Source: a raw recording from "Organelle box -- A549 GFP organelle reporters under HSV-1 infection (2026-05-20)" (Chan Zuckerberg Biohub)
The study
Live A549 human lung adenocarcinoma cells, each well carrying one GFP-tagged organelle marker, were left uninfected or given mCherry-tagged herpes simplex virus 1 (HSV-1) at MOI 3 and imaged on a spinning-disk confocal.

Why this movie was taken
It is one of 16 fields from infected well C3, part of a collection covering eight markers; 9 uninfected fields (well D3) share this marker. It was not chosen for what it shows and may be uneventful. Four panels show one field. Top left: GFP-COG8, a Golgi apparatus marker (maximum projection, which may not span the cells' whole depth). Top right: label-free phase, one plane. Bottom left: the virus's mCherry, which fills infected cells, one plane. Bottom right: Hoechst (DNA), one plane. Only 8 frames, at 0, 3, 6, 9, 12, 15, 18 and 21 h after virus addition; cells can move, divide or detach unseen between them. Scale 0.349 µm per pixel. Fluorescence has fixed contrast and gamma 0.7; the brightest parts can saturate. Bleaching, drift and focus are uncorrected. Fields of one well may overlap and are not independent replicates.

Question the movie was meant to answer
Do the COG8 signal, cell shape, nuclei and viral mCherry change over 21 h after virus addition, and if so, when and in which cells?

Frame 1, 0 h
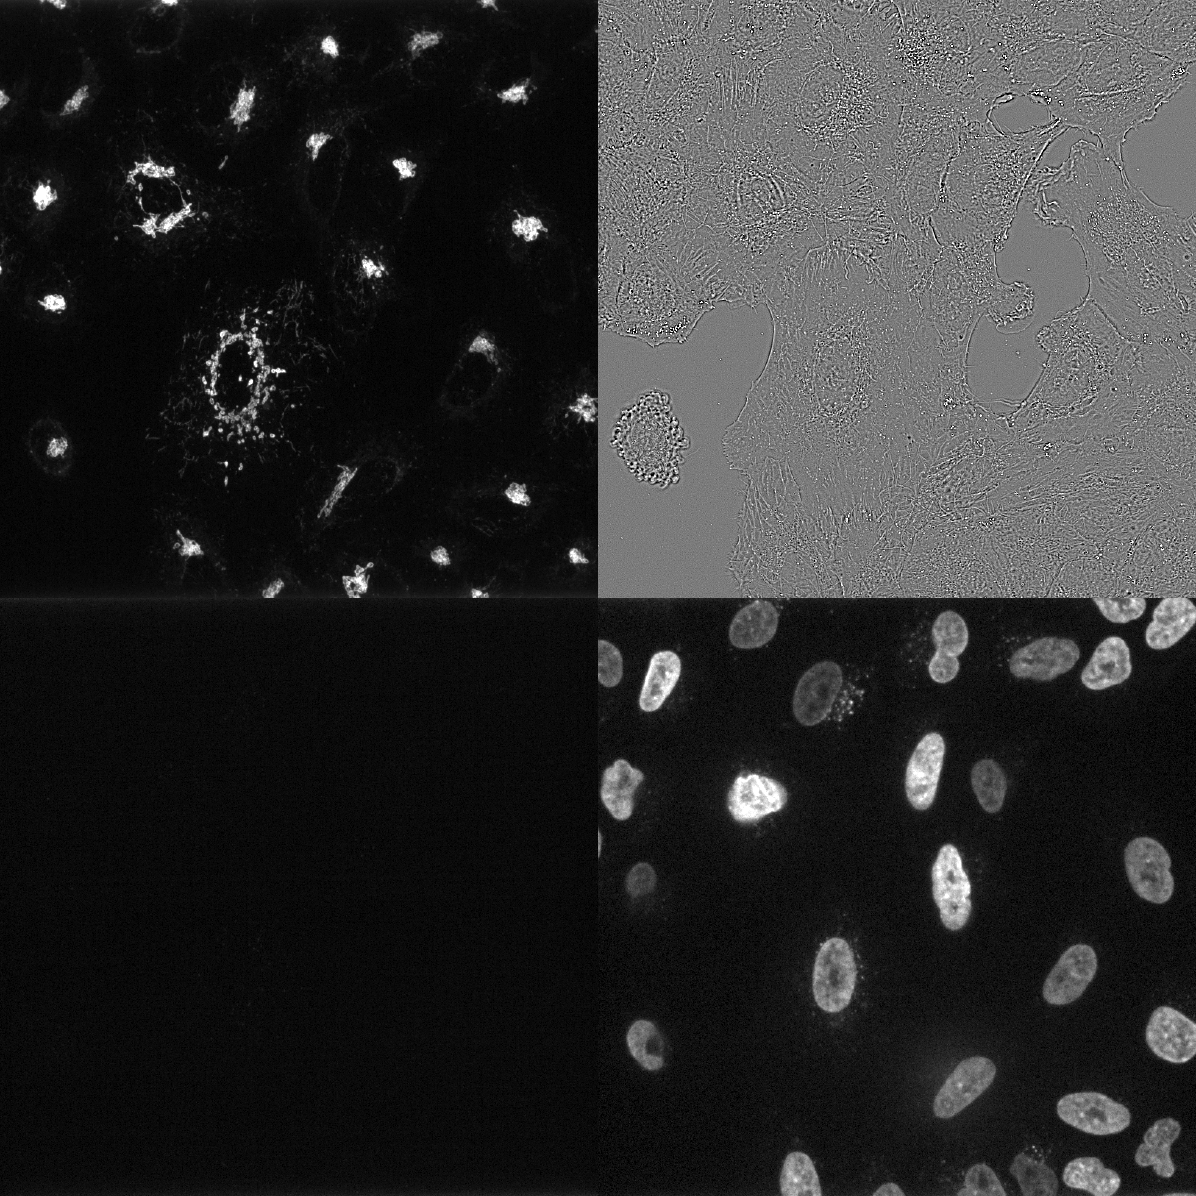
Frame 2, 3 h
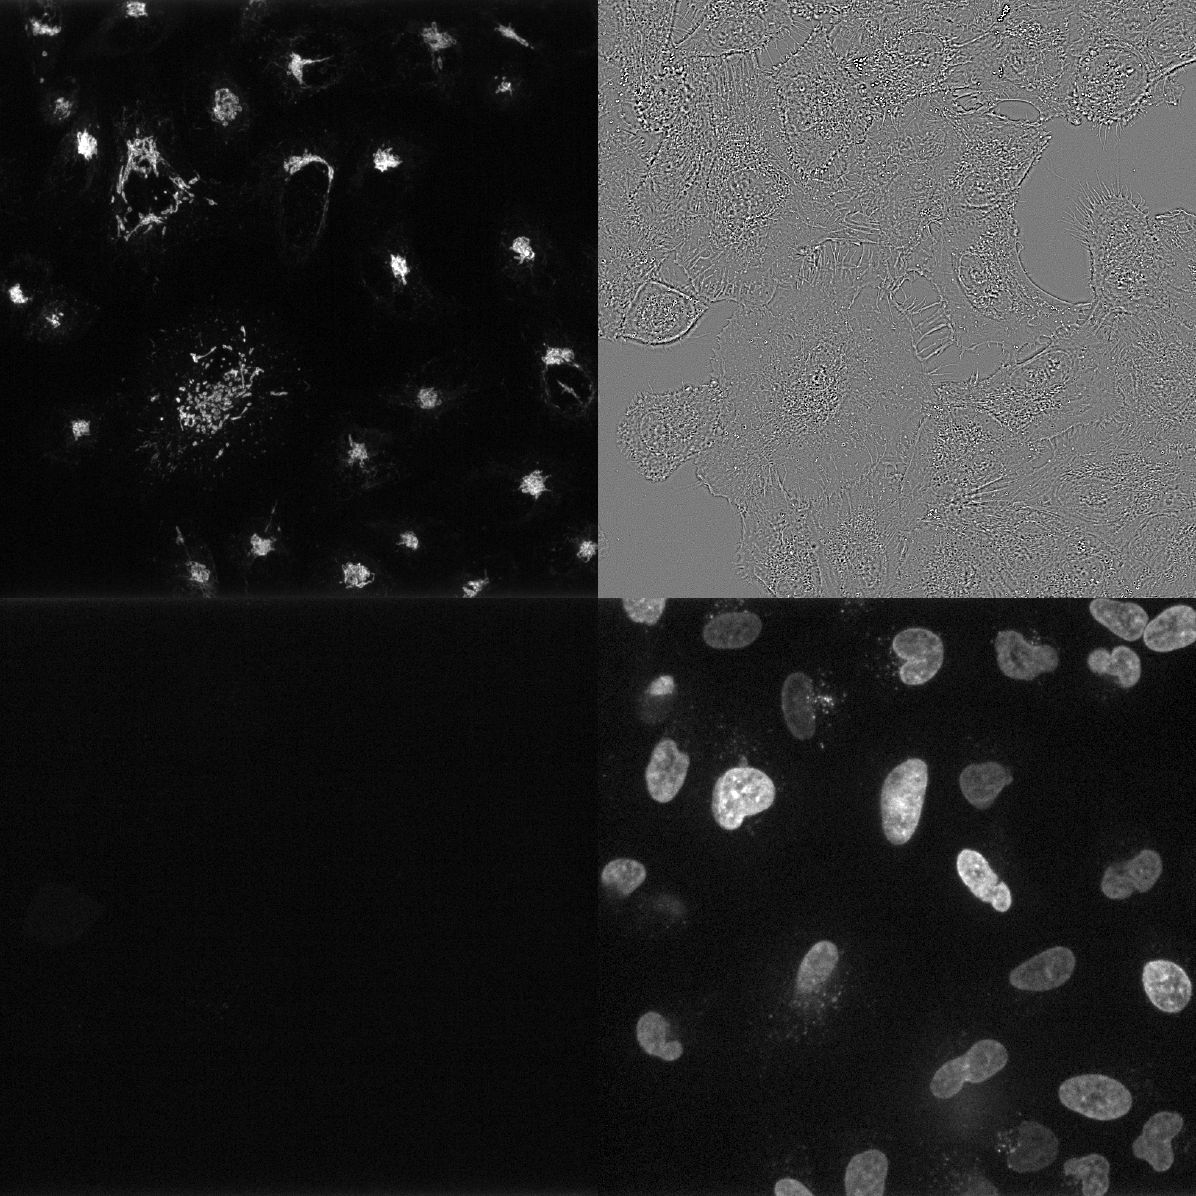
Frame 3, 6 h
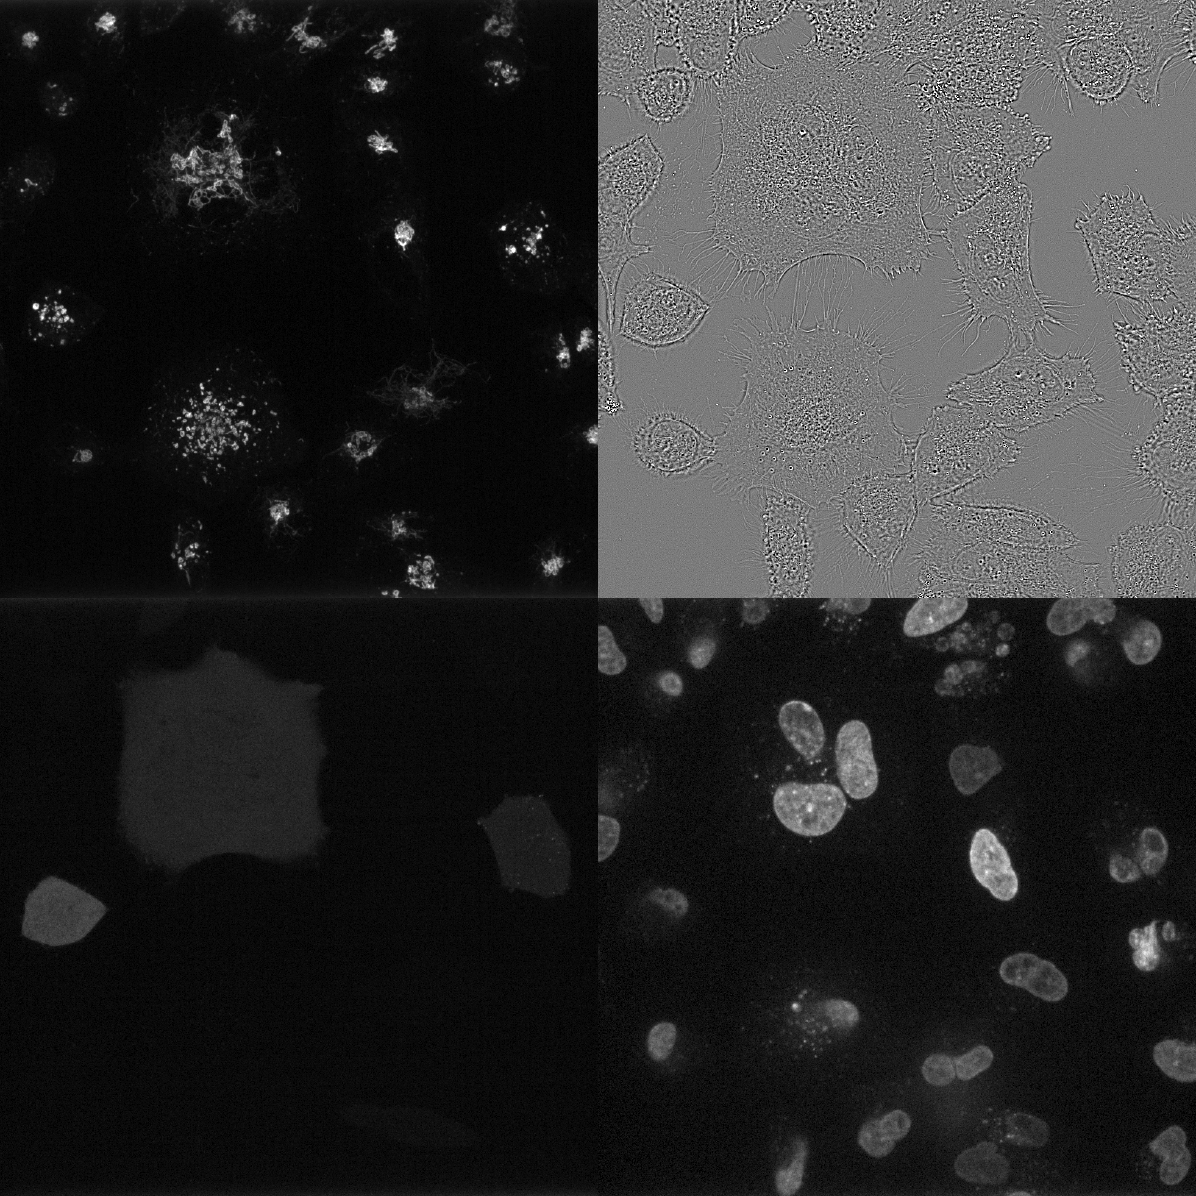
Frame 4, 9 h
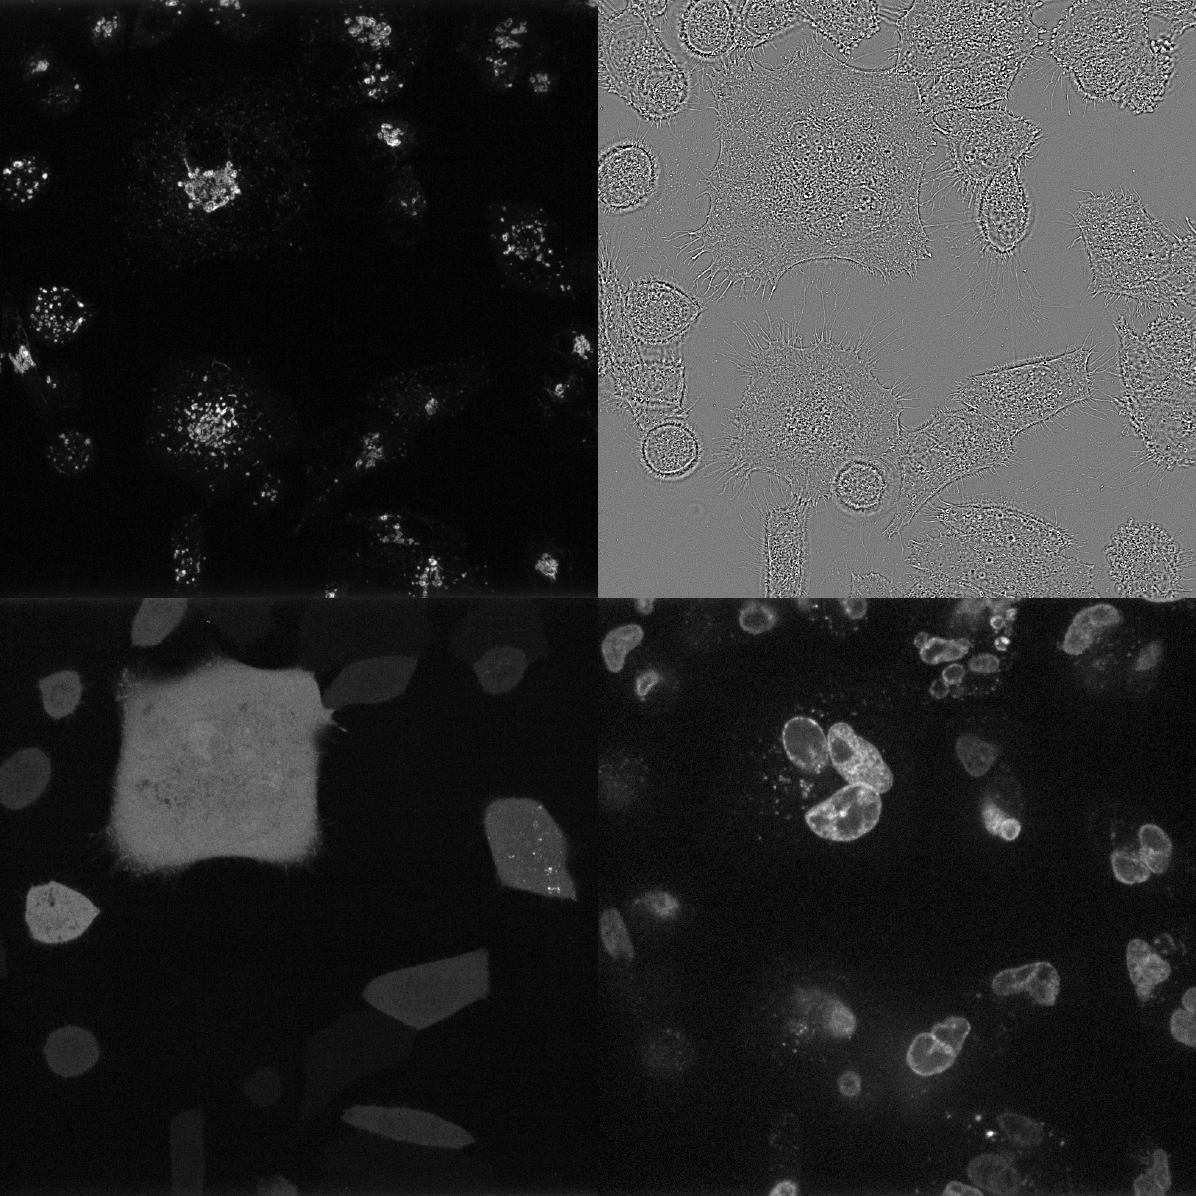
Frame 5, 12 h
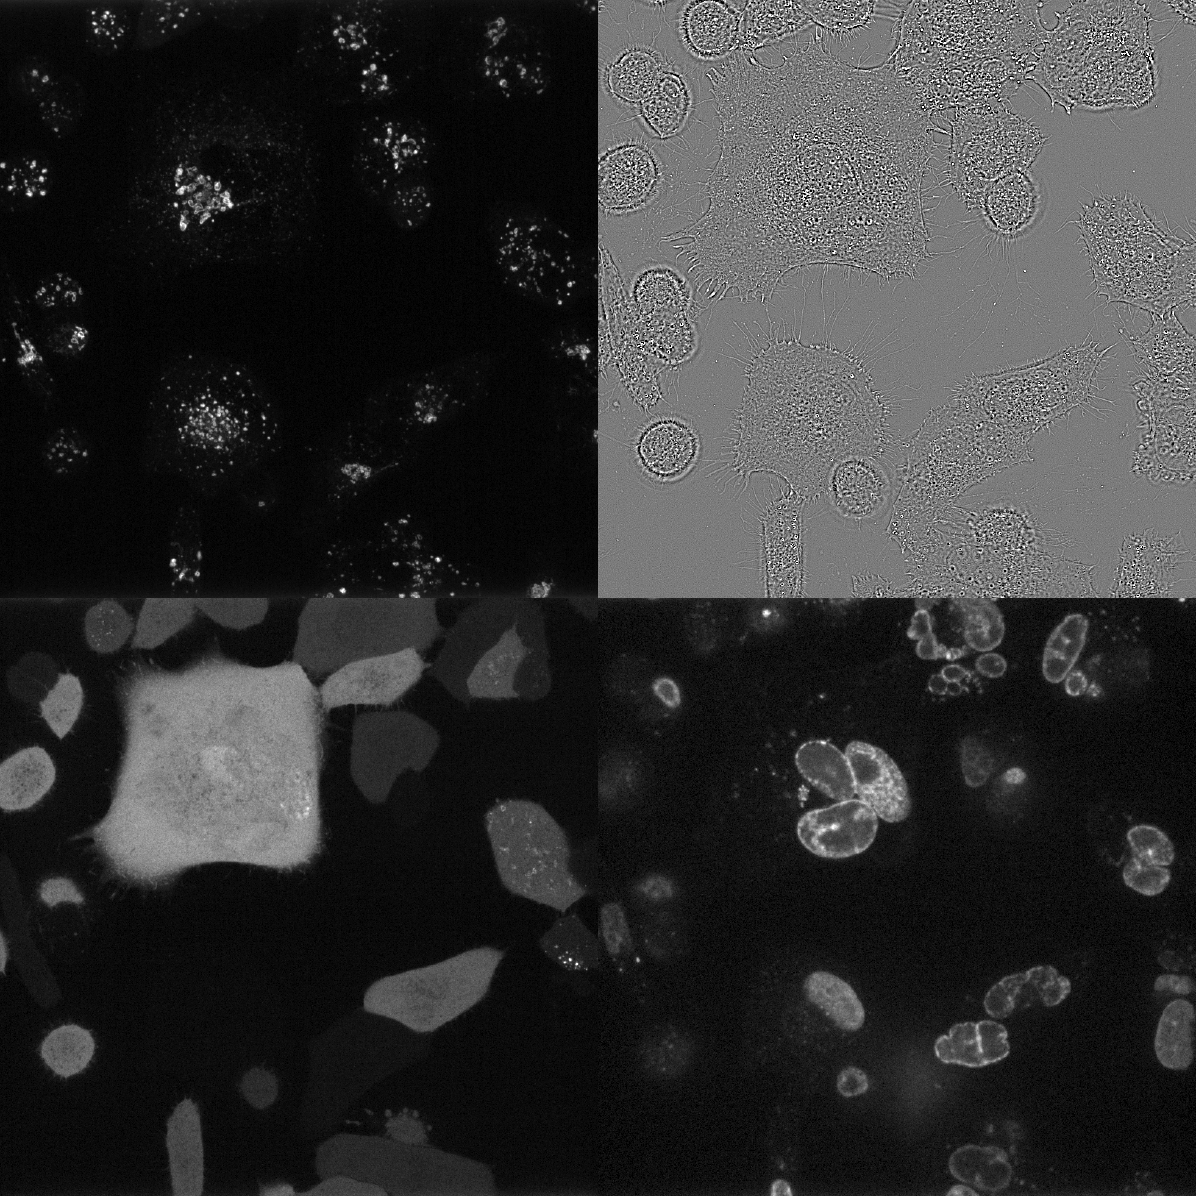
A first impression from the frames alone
Three cells almost certainly fuse between 3 and 6 h, as viral mCherry first appears there. At 3 h three nuclei lie in separate places, each with its own Golgi. At 6 h three nuclei share one even mCherry field and one Golgi. The dim nucleus gains Hoechst while the bright ones lose it, as expected if dye equilibrates through a shared cytoplasm. HSV-1 glycoproteins are known to drive fusion, but this is very early relative to detectable mCherry, and no other fusion is seen through 21 h. Inference: incoming virions bridging cells (fusion from without) or very early glycoprotein synthesis. Pre-existing contact or cytokinesis failure is less likely, because the neighbours' separate nuclei and Golgi disappear.

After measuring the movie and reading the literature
Infected cells merge within six hours of HSV-1
Between 3 and 6 hours after herpes virus was added, three neighbouring lung cancer cells became one large cell with three nuclei, evenly spread viral red protein and one pooled Golgi; similar large cells appeared by 6 hours in two of three other infected fields and in neither of two uninfected fields.

Untested first: the moment of fusion, the viral cause and the route. There are 3 h gaps, no membrane label, no inhibitor, no strain record and one well per condition.

What is seen is one clear event. At 3 h three A549 cells sit side by side, nuclei up to 57 µm apart, each with its own Golgi. At 6 h one outlined cell of about 4,850 µm2 holds three nuclei around one Golgi. Viral mCherry is flat over six cytoplasmic spots and three nuclei (47.5-52.8). Neighbours on the right remain separate and dark, so the three cells are accounted for.

Hoechst supports a merger. The dim nucleus rose x2.20, the only rise above x1.5 among 64 matched nuclei in six fields; its partners fell to x0.56 and x0.71. The spread among the three collapsed (log SD 0.86 to 0.26), while all 10 triples of unfused neighbours changed by -0.04 to +0.11. Summed Hoechst and Golgi signal followed the field. Against generality, a dim nucleus did not gain dye in C_3_1 or C_3_10, and matching recovered only part of the nuclei and makes errors, so dye exchange remains an inference from one event.

By 6 h, 3 of 4 infected fields each hold one body with three or more nuclei: 3 of 12 clear mCherry bodies, and the three largest. Parent cells were fully traced only in the main field; two nuclei of the C_3_15 body were adjacent from 0 h. C_3_10 has none at 6 h, but a pair separate then is binucleate at 9 h. Neither of two uninfected fields shows such a cell at 3-6 h, though borders there are invisible.

Could processing have made this? The GFP projection could make stacked Golgi look joined, and gamma could flatten brightness. But mCherry, Hoechst and phase are single planes that agree, gamma was removed before measuring, and an unfused cell enclosed by the C_3_15 body is plainly dark at 6 h. The 3 h excerpting hides the event itself.

Fusion of this trio is well supported, a viral cause probable, the mechanism open. ANG path virions fuse cells from 30-45 min at MOI 50. The nearest opened paper, PMC12499918, shows entry-linked syncytia by gK mutants with genome replication blocked. Early HSV-1 syncytia are thus known. New here is only the A549 example, its 3-6 h window and the Golgi pooling. The idea that fused cells express mCherry first fails: single cells are brighter.

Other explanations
1. Two neighbours left and a trinucleate cell moved in, about 3%. For: 3 h gap. Against: no such cell in the field at 3 h, nuclear sizes carry over, flanking cells retained, Golgi and Hoechst totals follow the field.
2. Overlapping or piled cells, about 2%. Against: flat mCherry over nine sites, one outline, one Golgi, persists to 21 h. Positive control: in C_3_15 an unfused cell enclosed by the large body is mCherry-dark at 6 h with its own Golgi, so separate cells are resolved.
3. Cytokinesis failure or pre-existing polykaryon, about 1% for this event: nuclei up to 57 µm apart with separate Golgi at 3 h. Not excluded for the two adjacent nuclei of C_3_15.
4. Spontaneous, non-viral fusion, about 10%. Against: 3 of 4 infected and 0 of 2 uninfected fields, all three bodies mCherry-positive. For: control borders invisible, one well each.
5. Hoechst change from focus, chromatin or uptake rather than exchange, about 25% for that sub-claim. For: one plane; gain absent in C_3_1 and C_3_10. Against: edges equally sharp, dim already at 0 h, only 1 of 64 matched nuclei rises.

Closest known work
Nearest, opened: PMC12499918. Same: HSV-1 gK mutants form syncytia despite foscarnet block of genome replication, attributed to entry; early syncytia discussed. Differs: Vero cells, known mutants, EGFP snapshots, no Golgi or Hoechst tracking. Left as new: only the A549 example, its 3-6 h window, and Golgi pooling in the same interval.
- PMC1779275 (opened). Same: HSV-1 virions fuse cells early. Differs: ANG path, CHO-nectin-2 cells, MOI 50 with cycloheximide, evident at 30-45 min, about 27% fused at 3 h.
- PMC5962101 (opened). Same: HSV-1 syncytia, MOI 0.5-3. Differs: syncytial mutants or salubrinal, 12-24 h endpoints; says cell fusion rarely occurs in HSV-1 infections.
- PMC10892784 (opened). gB residues 553 and 855 give fusion from without and syncytia; mechanism only.
- PMC8472851 (opened). Review: virus-induced cell fusion needs glycoproteins on cell surfaces plus accessory proteins.
- PMC7948757, PMC5671993 (abstract openings only). HSV-1 imaging of infection stages and of expression onset; early fusion not mentioned there.

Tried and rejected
- Field overlap as source of repeats: no convincing overlap. Best matches are small edge or corner patches (0.71-0.86 among infected pairs), and infected-uninfected pairs score as high (0.69-0.93); a shifted-copy control scored 1.0.
- Fused cells light up first: rejected. Single cells are brighter at 6 h (44.0 vs 22.1 in the main field; 51.7 vs 18.8 in C_3_15).
- First body counts included edge-row glow, also present in uninfected fields; redone with those rows removed. Patchy bodies below mean 7 were not counted as positive.
- Dye gain as a general signature: not sustained in C_3_1 or C_3_10.
- 'No other fusion through 21 h' in the main field was not tested by counting; other fields contradict it for the well.

